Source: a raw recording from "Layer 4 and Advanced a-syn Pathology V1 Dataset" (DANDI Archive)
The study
Alpha-synuclein preformed fibrils, which seed Lewy-like aggregates, were injected into mouse primary visual cortex (V1), and neuronal calcium was imaged there in vivo. The collection follows layer 4 activity 3-6 months after injection (Scnn1a-Cre:GCaMP8s mice) and an advanced stage at 11-13 months (Thy1-jRGECO1a mice).

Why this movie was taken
It is one of many runs, a spontaneous activity run in live mouse Scnn1a-Cre:GCaMP8s 1161, 4 months after injection; the file does not say whether fibrils or control. GCaMP8s, mainly in layer 4 excitatory neurons, brightens when they fire; it does not label aggregates. Left: two-photon fluorescence, fixed contrast. Right: same field, dF/F above each pixel's 30th percentile in this clip, 0% (black) to +65% (white), smoothed, dim pixels damped; fine speckle is noise, embossed edges are tissue motion. Excerpt of raw frames 1686-2285 of 3000 (10 Hz), 4 averaged per frame: 150 frames, 0.4 s apart, 0-59.6 s. Averaging blurs fast events. Frames were rigidly aligned (largest shift 3 px); bleaching was not corrected. Scale not recorded; the picture may be rotated or mirrored. No stimulus is stated. The clip was not chosen for its content and may be uneventful.

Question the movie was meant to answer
What spontaneous calcium activity, if any, occurs in this field, where and when, and do cells change together or separately?

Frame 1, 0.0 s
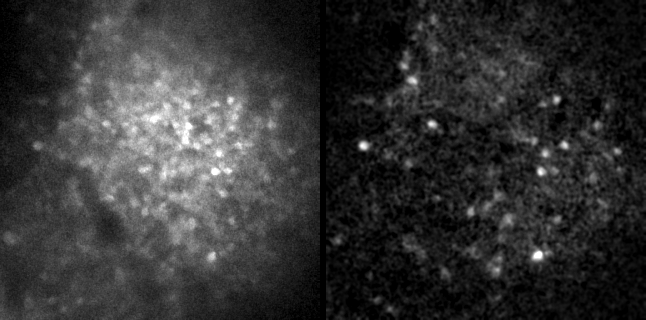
This is the layer 4 network of mouse visual cortex, the main cortical target of thalamic input, where densely packed excitatory neurons excite one another and are held in check by local inhibitory cells that the sensor mostly does not label. When a neuron fires, calcium enters through voltage-gated channels and GCaMP8s brightens, then dims as calcium is cleared. With no stimulus stated, the run asks what the circuit does on its own, and whether cells fire together or separately. Alpha-synuclein aggregates could alter that balance by impairing synapses, but this animal's treatment is unknown and aggregates are unlabelled.

The labelled neurons form a crowded central patch that thins outward; a dark gap on one flank is probably a blood vessel shading or displacing them. Activity is already sparse and distributed: roughly a dozen cell-body-sized spots stand clearly above their own baselines, including isolated cells at the patch's edge and a loose cluster within it, while most neighbours stay near baseline. Resting brightness is a poor guide, since it also reflects expression and focus. A faint, diffuse elevation in part of the patch may be neuropil or out-of-focus cells. One frame cannot show whether these cells are rising or decaying, or started together.

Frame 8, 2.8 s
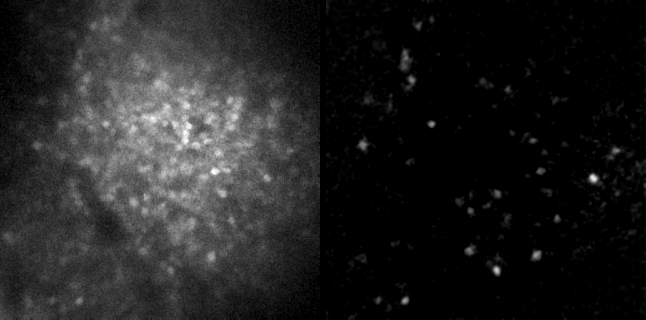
The network is settling out of a weakly shared active state while individual neurons keep their own timing. The diffuse signal between cell bodies rises slightly by 0.8 s, then collapses across nearly the whole patch between 2.0 and 2.8 s. This is probably neuropil calcium falling as many axons and dendrites quiet together, although a slight focus shift or change in illumination could also dim the field.

Against that common fall, single cells diverge. A neuron on the flank opposite the vessel-like gap switches on between 0.4 and 0.8 s and is still well above baseline at 2.8 s, suggesting a sustained burst or repeated spikes. Two cells active at the start, one at each edge of the patch, fade over seconds, while another near the fading lower cell brightens by 1.6–2.0 s. A small group in the upper patch brightens from about 0.8 s within a diffuse halo, then fades, perhaps reflecting shared local input. So cells overlap in activity, but their onsets are staggered.

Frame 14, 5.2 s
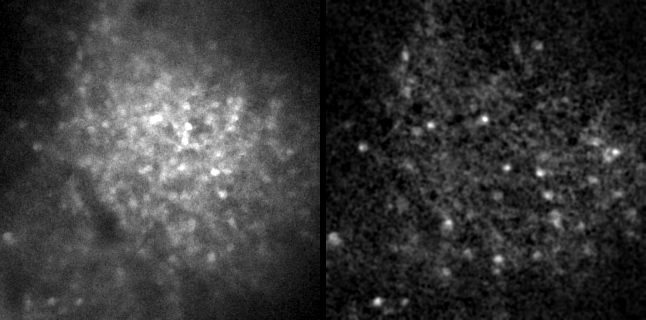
The layer 4 network passes from its quiet spell into a new, loosely shared rise that recruits a largely different set of neurons. The diffuse signal between cell bodies recovers by 3.6 s, wavers, then rises across much of the patch at 5.2 s. Together with it, several scattered cells brighten: one near the patch's centre and another toward the lower patch appear at 5.2 s, while a third central cell and one in the sparse lower corner had already started by 4.8 s. This near-coincidence suggests common excitatory drive, thalamic or recurrent, pushing only some cells past threshold; 0.4 s sampling cannot order their spikes.

The previously brightest flank neuron meanwhile fades over about 2 s and is weak by 5.2 s. GCaMP8s normally decays faster than that, so its firing probably tapered off rather than stopping abruptly. An isolated cell beyond the vessel-like gap's side of the patch stays active throughout, on its own schedule.

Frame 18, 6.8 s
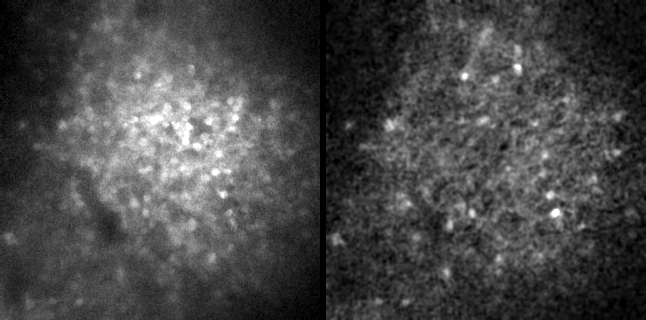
The layer 4 network swings quickly between shared states, while individual neurons follow them only loosely. The diffuse signal climbs further at 5.6 s, mainly on the patch side away from the vessel-like gap, collapses by 6.0 s and stays low at 6.4 s, then returns across nearly the whole patch at 6.8 s. Such quick swings fit neuropil calcium following alternating bouts of population input and quiet, though slight tissue or focus movement could add to the last rise, when the texture looks streaked.

Two lower-patch cells show the independence: one brightens by 5.6 s, the other by 6.0 s, and both stay bright through the trough, so their spiking or lingering calcium does not need a raised background. By contrast, two upper-patch cells and a small group at the patch's edge brighten abruptly with the 6.8 s rise, probably sharing its drive. The central and lower-corner cells active at 5.2 s fade, so participation turns over within about 1–2 s.

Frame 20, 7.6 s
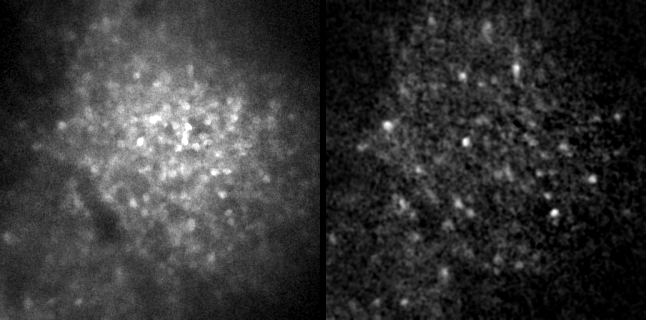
The layer 4 network comes down from its brief shared rise in steps, and individual neurons keep firing or begin to fire during the fall. The diffuse signal is still strongly raised at 7.2 s and has lost about half of that rise by 7.6 s. It is already back near its usual level on the flank away from the vessel-like gap but still raised on the vessel side. Because the haze outlasts the streaked texture of 6.8 s, motion alone is unlikely to explain that rise. Neuropil calcium probably followed a brief bout of shared input that is ending unevenly across the patch, though a focus or blood-flow change could contribute.

One cell within the group at the vessel-side edge peaks at 7.2 s, just after the shared rise, and remains bright at 7.6 s. A neuron in the inner patch then appears abruptly at 7.6 s, as the background falls, so its burst is probably driven by its own inputs. The brightest lower-patch cell stays active while its neighbour fades, which argues against a common signal controlling both.

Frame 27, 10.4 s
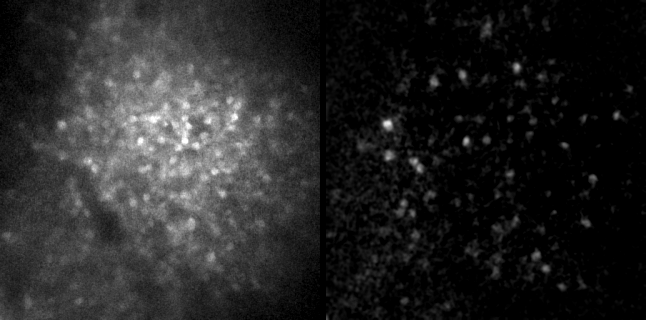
The layer 4 network completes another shared rise and fall, and different local sets of neurons join at different moments within it. The diffuse signal bottoms out at 8.0 s, recovers by 8.4 s, stays raised through 10.0 s, then collapses across most of the patch by 10.4 s. With the recovery, a central cell and several on the flank away from the vessel-like gap switch on. A tight cluster beside the gap lights together at 8.8 s, and a neighbouring pair at that edge is bright by 10.0 s. Nearby cells may share local input, but the gaps between these sites do not establish a travelling wave.

The inner-patch neuron dims at 8.4 s and surges again at 8.8 s, and the vessel-side edge cell, faded by 8.4 s, is bright again by 9.6 s, so both probably fire repeated bursts. They and the pair outlast the final collapse. Slowly clearing calcium or continued spiking could explain that, though a focus shift may exaggerate the background's fall.

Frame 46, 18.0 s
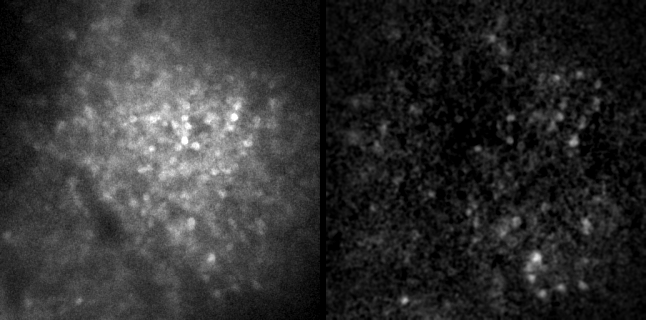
The layer 4 network falls to its lowest level so far and then recovers with a different set of bright cells. At 11.2 s the diffuse signal is about 22% below its usual level and nearly every cell sits at or below baseline, with only faint remnants of the earlier active cells. Fluorescence jumps back across most of the field by 12.4 s, sags again by 13.2 s, mainly in the upper patch and the flank away from the vessel, and is restored by 14.4 s.

Individual neurons still keep separate schedules. A central cell is bright from 12.4 to 16.4 s and then fades, a neighbour peaks only at 16.8 s, and a cell on the flank opposite the vessel stands out by 18.0 s. In the lower patch a small group stays raised after 12.4 s, but its members peak at different times, one at 16.0 s and another at 18.0 s, which fits separate bursts better than one shared one.

The cell texture survives the low, so a lasting focus shift is unlikely. The haze loses about twice as large a fraction as the fixed pattern of cells, so dimmer light alone does not explain it and quieter neuropil may contribute. Yet the dim corners beyond the patch fall as much, and in mouse visual cortex blood-vessel changes move even calcium-insensitive GFP signals (PMC12119086). This field-wide part therefore cannot be read as neuronal alone.

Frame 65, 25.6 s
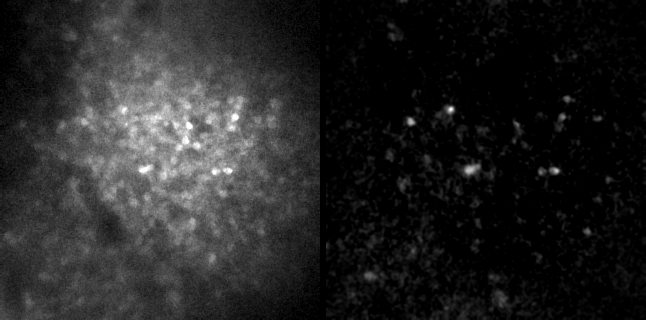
The layer 4 network passes through another deep, shared low and emerges with a new, sparse set of active neurons. The lower-patch group fades through 21.6 s, while a neuron on the flank away from the vessel-like gap rises from 19.6 s and stays intense from 20.4 to about 22.4 s. The diffuse signal makes a brief rise at 22.0 s, then falls to about 19% below its usual level by 23.2 s. By then nearly all other cells and the neuropil are at or below baseline, yet this neuron stays visible, weaker but persisting to 25.6 s. Repeated spiking is more likely than one slowly clearing transient. The cell texture stays recognisable during the low, so a pause in population input is plausible, though a blood-flow or illumination change could still dim the field.

As the background partly returns at 24.0 s, a compact inner-patch spot, perhaps two touching cells, brightens first, and an upper-patch cell follows by 24.4 s. Both strengthen by 25.6 s, a vessel-side cell peaks at 25.2 s and an adjacent pair on the far flank stands out at 25.6 s, although the surrounding haze has fallen again. These neurons probably share some local drive, but their bursts do not require a high neuropil signal.

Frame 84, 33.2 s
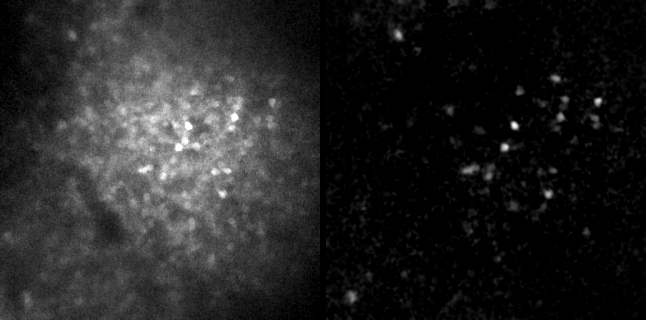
The layer 4 network passes its activity to a new set of neurons, several of which stay active far longer than the shared background swings. The neuropil signal creeps up to 27.2 s, and during that rise a flank neuron bursts from 26.0 to 28.0 s while the compact inner-patch spot and a cell beside it brighten strongly. The background then drops to about 12% below its usual level by 28.4 s and returns by 29.6 s.

At 29.2 s, with the background only back to its usual level, a central neuron, one in the lower patch and another flank cell switch on together, and the cell beside the compact spot surges again. Common drive may have recruited them, but that flank cell is nearly gone by 30.8 s, so they do not share a time course. The central neuron stays intense to 33.2 s and the lower-patch neuron to 32.4 s, too long for one GCaMP8s transient, so both probably keep spiking. A close neighbour of the central neuron joins by 31.6 s. An outer-flank cell switches on at 32.4 s, and at 33.2 s it and two isolated cells stand out despite low neuropil. The compact spot's two lobes change in relative brightness, which supports two touching neurons.

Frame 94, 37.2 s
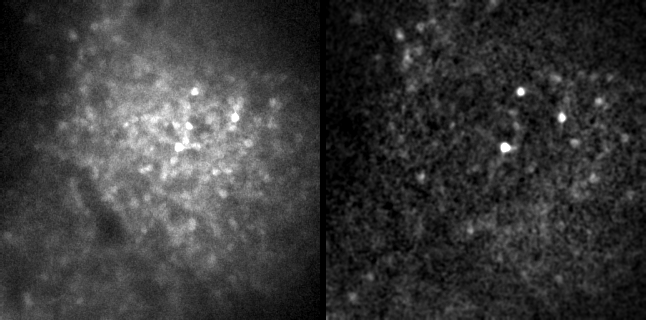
The layer 4 network passes through another shared low, then concentrates its strongest activity in three neurons. The neuropil and most cells sink from 33.6 s and are lowest at 34.4 s, about 15% below their usual level, though the cell texture remains recognisable. The lower cell of the central pair weakens least, and the isolated cell beyond the upper patch also stays visible. A pause in population input fits, with a blood-flow or illumination change still possible.

The diffuse signal returns by 35.2 s. An upper-patch neuron climbs with it, from near baseline at 34.8 s to an intense burst by 35.6 s, and the lower central cell surges by 36.0 s; both remain intense to 37.2 s, probably through sustained spiking. The other central cell stays weak, so even close neighbours separate. The third neuron flares only between 36.4 and 37.2 s, as the outer-flank cell fades. It is the same flank neuron that burst at 20.4 s, so the circuit reuses some cells while the active set changes. Shared drive may raise excitability, but each cell's own inputs probably set when it bursts. The late neuropil rise is strongest in the lower patch, away from these three cells.

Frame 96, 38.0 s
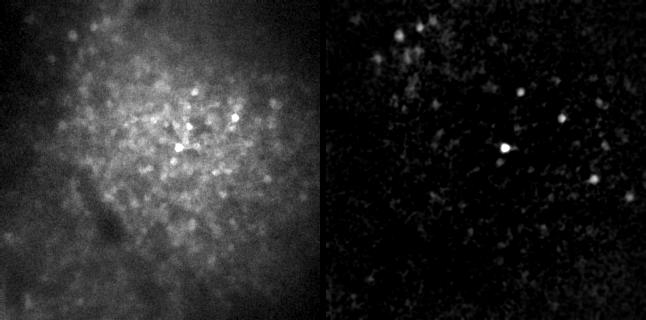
The layer 4 network drops abruptly into another shared low, and its three strongest neurons part ways. The neuropil signal is still raised at 37.6 s, then falls across nearly the whole patch by 38.0 s. Cell positions and texture hold steady, so a pause in population input is plausible, though dimming or a slight focus shift remains possible.

The upper-patch and outer-flank neurons begin fading by 37.6 s, before that collapse, so their bursts probably ended on their own and calcium is now being cleared. The lower central cell stays at the display ceiling, so it probably keeps spiking, but any change in its rate is hidden. Its short side extension could be a proximal dendrite or a touching neighbour.

Two cells lower on the outer flank brighten by 37.6 s and persist through the low, as does a loose group at the sparse upper edge, where one member strengthens at 38.0 s. That group may share local input.

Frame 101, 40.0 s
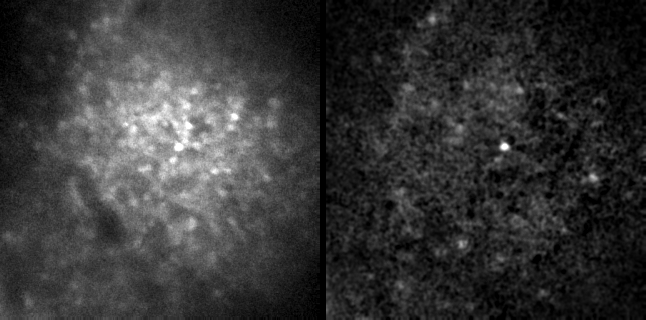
The layer 4 network climbs out of its shared low into a mild, diffuse rise, while most of the previous burst cells wind down. The neuropil signal begins recovering at 38.4 s in the upper and vessel-side patch, spreads across the field by 38.8 s and holds to 40.0 s, becoming most evident in the upper inner patch. This probably reflects renewed population input, but few cells burst strongly with it.

An inner-patch neuron brightens at 38.8 s and its neighbour by 39.2 s, when the cell below the lower central neuron also strengthens; all then weaken. The upper-patch and outer-flank neurons dip and partly recover with the background before fading, so some of their late signal is probably surrounding neuropil. The upper-edge group fades to mainly one member. Cells also look softer by 40.0 s, so a focus shift may exaggerate these losses.

The lower central neuron remains intense, about four seconds after its surge, which supports continued spiking through both the low and the recovery.

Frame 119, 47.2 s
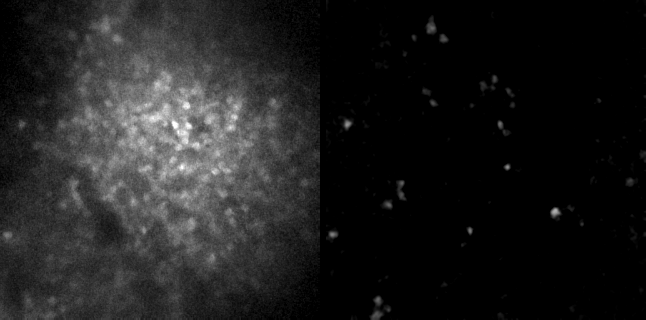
The layer 4 network hands its activity through several small groups of neurons, then falls into another shared low. The lower central neuron dims from 40.8 s and is near baseline by 42.4 s, so its long burst has probably ended. A lower-patch cell switches on at its place in the sequence, peaking at 40.4 s and staying bright past 41.6 s before fading slowly, and a cell at the far edge of the field is bright from 40.4 to 44.4 s.

Two close neighbours in the upper vessel-side patch are active by 42.0 s and a third joins by 42.4 s, which suggests common local input. They then diverge: the first two weaken as the third strengthens and stays bright to 44.8 s. The cluster beside the vessel-like gap and an isolated cell beyond it stand out at 44.8 s, and another central neuron is bright from 45.2 to 46.4 s.

The neuropil signal sinks first in the lower patch by 42.4 s, partly recovers by 44.8 s, then drops everywhere by 47.2 s, to about 13% below its usual level. Scattered cells remain above baseline, including one on the lower outer flank. The fixed pattern of cells keeps its texture and dims nearly as much as the haze, so reduced light, for example through blood absorption, could account for most of this low and a true pause in input is not needed.

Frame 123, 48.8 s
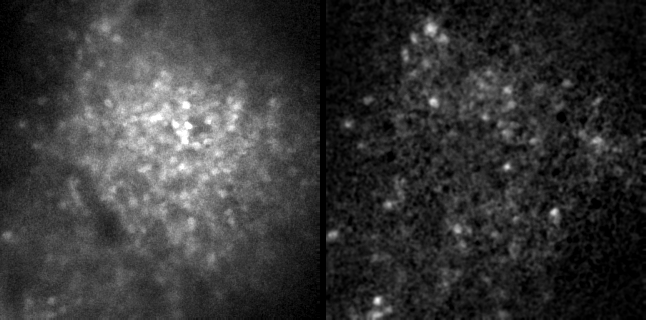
The layer 4 network climbs out of its shared low, and a few neurons burst before the wider population recovers. At 47.6 s nearly all cells and the neuropil are still suppressed, yet a close pair in the sparse lower corner brightens sharply and stays bright to 48.8 s. Their spiking therefore did not need raised population activity, though they may share local input.

The neuropil signal returns from 48.0 s, first in the upper inner patch, and covers most of the field by 48.8 s. The lower outer-flank neuron, the same cell that was active around 6–8 s, had begun rising before the low; it surges at 48.0 s and dips slightly by 48.8 s, while the background is still climbing. The upper vessel-side neuron that outlasted its two neighbours at 44.8 s brightens again from 48.4 s, and the upper-edge group strengthens at 48.8 s. Renewed recurrent or thalamic drive could explain the broad rise, but the fixed cell pattern brightens almost in step with the haze, and so do the dim corners beyond the patch, so returning light, perhaps through less blood absorption, probably contributes. The separate cell time courses are firmer evidence of individual bursts.

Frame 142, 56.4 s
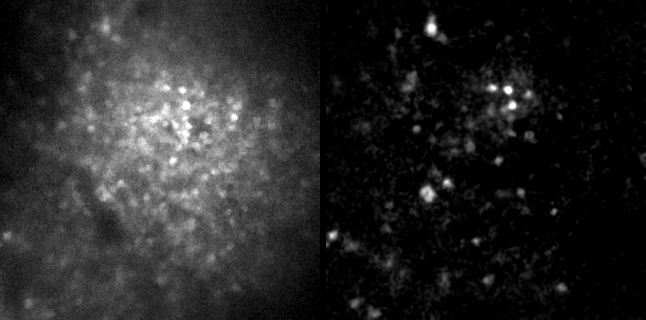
The layer 4 network runs at its usual level with scattered bursts, then passes through a broad shared rise, closely followed by one of the clearest local co-activations so far. A central neuron and the lower outer-flank neuron peak together near 49.6 s, as the neuropil signal eases back only to its usual level. The flank neuron fades by 53.6 s and bursts again at 54.0–54.4 s, so its spiking comes in separate bouts.

In the lower patch one cell is bright from 51.2 to 54.4 s and several scattered neighbours join by 54.0 s. The lower-corner pair separates: one member fades while the other brightens again from 52.8 s. The far-flank neuron that burst at 20.4 s and 37.2 s fires a third time between 52.4 and 53.6 s.

The diffuse signal peaks at 54.4 s, about 10% above its usual level. At 55.6 s, during a second, smaller rise, three close upper-patch neurons brighten within one frame inside a diffuse halo. Two cells beside the vessel-like gap, one already rising at 55.2 s, and a distant cell at the sparse upper edge brighten at almost the same time. The trio peaks at 56.0–56.4 s while the field around it falls back, so it probably shares local input and its burst began before the fall. The distant cells suggest a wider drive as well, which 0.4 s sampling cannot order. All of these cells also brighten in raw fluorescence.

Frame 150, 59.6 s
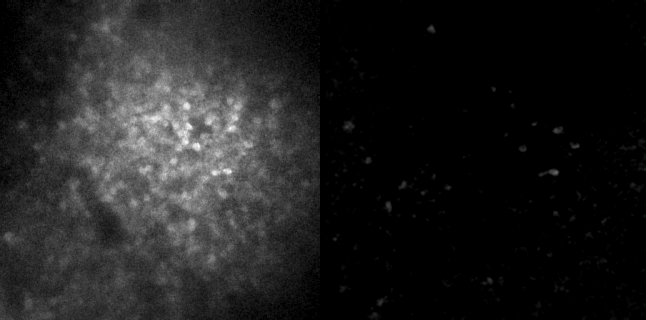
The layer 4 network sinks into its deepest shared low of the clip, and the upper-patch group fades together. The neuropil haze is weak at 56.8 s and partly returns at 57.2 s, when the picture is smeared by tissue movement. It then plunges to about 27% below its usual level at 58.4 s. The trio and a weaker fourth neighbour dim at unequal rates: one trio cell holds up best through 58.4 s, probably because it spiked later or more. An upper vessel-side neuron brightens briefly at 57.2–57.6 s, and another below the trio, already active at 56.0 s, stands out again before both weaken.

From 58.8 to 59.2 s almost no cell exceeds baseline. The fixed pattern of cells stays crisp but dims by about 17%, less than the haze, while the dim corners beyond the patch fall as much as its centre. A pause in input therefore probably combines with a field-wide loss of light, which would also make the fading look faster. By 59.2 s the field is already recovering. At 59.6 s a pair on the outer flank brightens clearly with a few scattered neighbours; it is the pair that was active at 25.6 s.

The clip ends with another set of cells emerging, some of them seen before: local groups overlap, but most neurons keep separate schedules.

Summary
Layer 4 excitatory neurons receive thalamic input and excite one another, while inhibition limits how many fire. GCaMP8s reports the resulting calcium entry. Over this minute the network kept a sparse, changing set of neurons active: about a dozen stood out at 0.0 s, and largely different ones at 7.6, 33.2 and 40.0 s. Most bursts lasted about 1–3 s, but some persisted. A lower central neuron was bright from 31.6 s, stayed visible through the 34.4 s low, and held the display ceiling from 36.0 to about 40.4 s, probably through sustained spiking, before nearing baseline by 42.4 s. Some neurons returned: one far-flank cell burst at about 20.4, 37.2 and 53.2 s, and a lower outer-flank cell at 6–8 s, 47–51 s and 54 s.

Around these cells, the diffuse signal rose and fell across the field, with brief swings (5.6–10.4 s), a last broad peak at 54.4 s, and lows at 11.2, 23.2, 28.4, 34.4, 47.2 and 58.4 s, reaching 12–27% below its usual level. Pauses in population input could contribute, but so probably does a field-wide loss of light. Small local groups sometimes brightened together, most clearly three upper-patch neurons from 55.6 s, as the diffuse signal was raised rather than falling. New and returning cells were emerging at 59.6 s.

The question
The movie answers partly. Spontaneous activity occurs throughout the clip as staggered bursts in scattered neurons, across the dense patch and at its sparse edges. Cells change mostly separately: at 7.6 s an inner-patch neuron appears while the background falls, and at 40.0 s one central neuron stays intense while most others are weak. Some neighbours overlap (42.4 and 55.6–56.4 s), so local co-activation also occurs.

Whether the field-wide swings are neuronal is unclear. Even the dim corners beyond the patch fall nearly as much as its centre, which points to an optical or vascular part. But in the lows at 11.2 and 58.4 s the haze loses a clearly larger fraction than the fixed pattern of cells, so dimmer light alone does not explain them, whereas at 47.2 s it nearly does. The 0.4 s sampling cannot order spikes. With treatment unknown and aggregates unlabelled, nothing here can be attributed to alpha-synuclein.

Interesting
1. The deepest lows are 11–13 s apart, but a low at 28.4 s almost as deep as that at 47.2 s breaks the series, and one minute holds too few cycles to establish a rhythm. Slow arousal changes or vasomotion could produce them; in mouse visual cortex, blood-vessel changes move even calcium-insensitive GFP signals (PMC12119086), while neuropil activity is itself coherent over at least 200 µm (PMC5519560). Two other runs of this animal show field-wide swings nearly as large, without such deep lows. A power spectrum of the full run, with vessel diameter, pupil and locomotion recordings and a calcium-insensitive reference fluorophore, would separate these.

2. Some neurons stay active for several seconds through the shared lows, notably the lower central neuron at 31.6–41 s. They may have strong persistent input or high excitability. I am fairly confident of the prolonged calcium signal, less so of the spiking. Unaveraged data with neuropil subtraction, then targeted electrical recording, would test this. Nine months after fibril injection into the striatum, layer 2/3 cells of mouse somatosensory cortex were more active and more synchronous than controls (PMC8643497), so comparing known fibril and control animals here would be worthwhile.

3. Close neighbours sometimes activate together, then fade unequally (42.4–44.8 s, 55.6–58.4 s). Across the clip, cells within about 20 pixels of each other are more correlated than time-shifted traces once the field-wide signal is removed (mean r about 0.22, chance below 0.06). That excess halves or vanishes when the local haze is also subtracted, so shared input and optical overlap both remain possible. Holographic stimulation of single members, with neuropil-corrected cell traces, would test it.

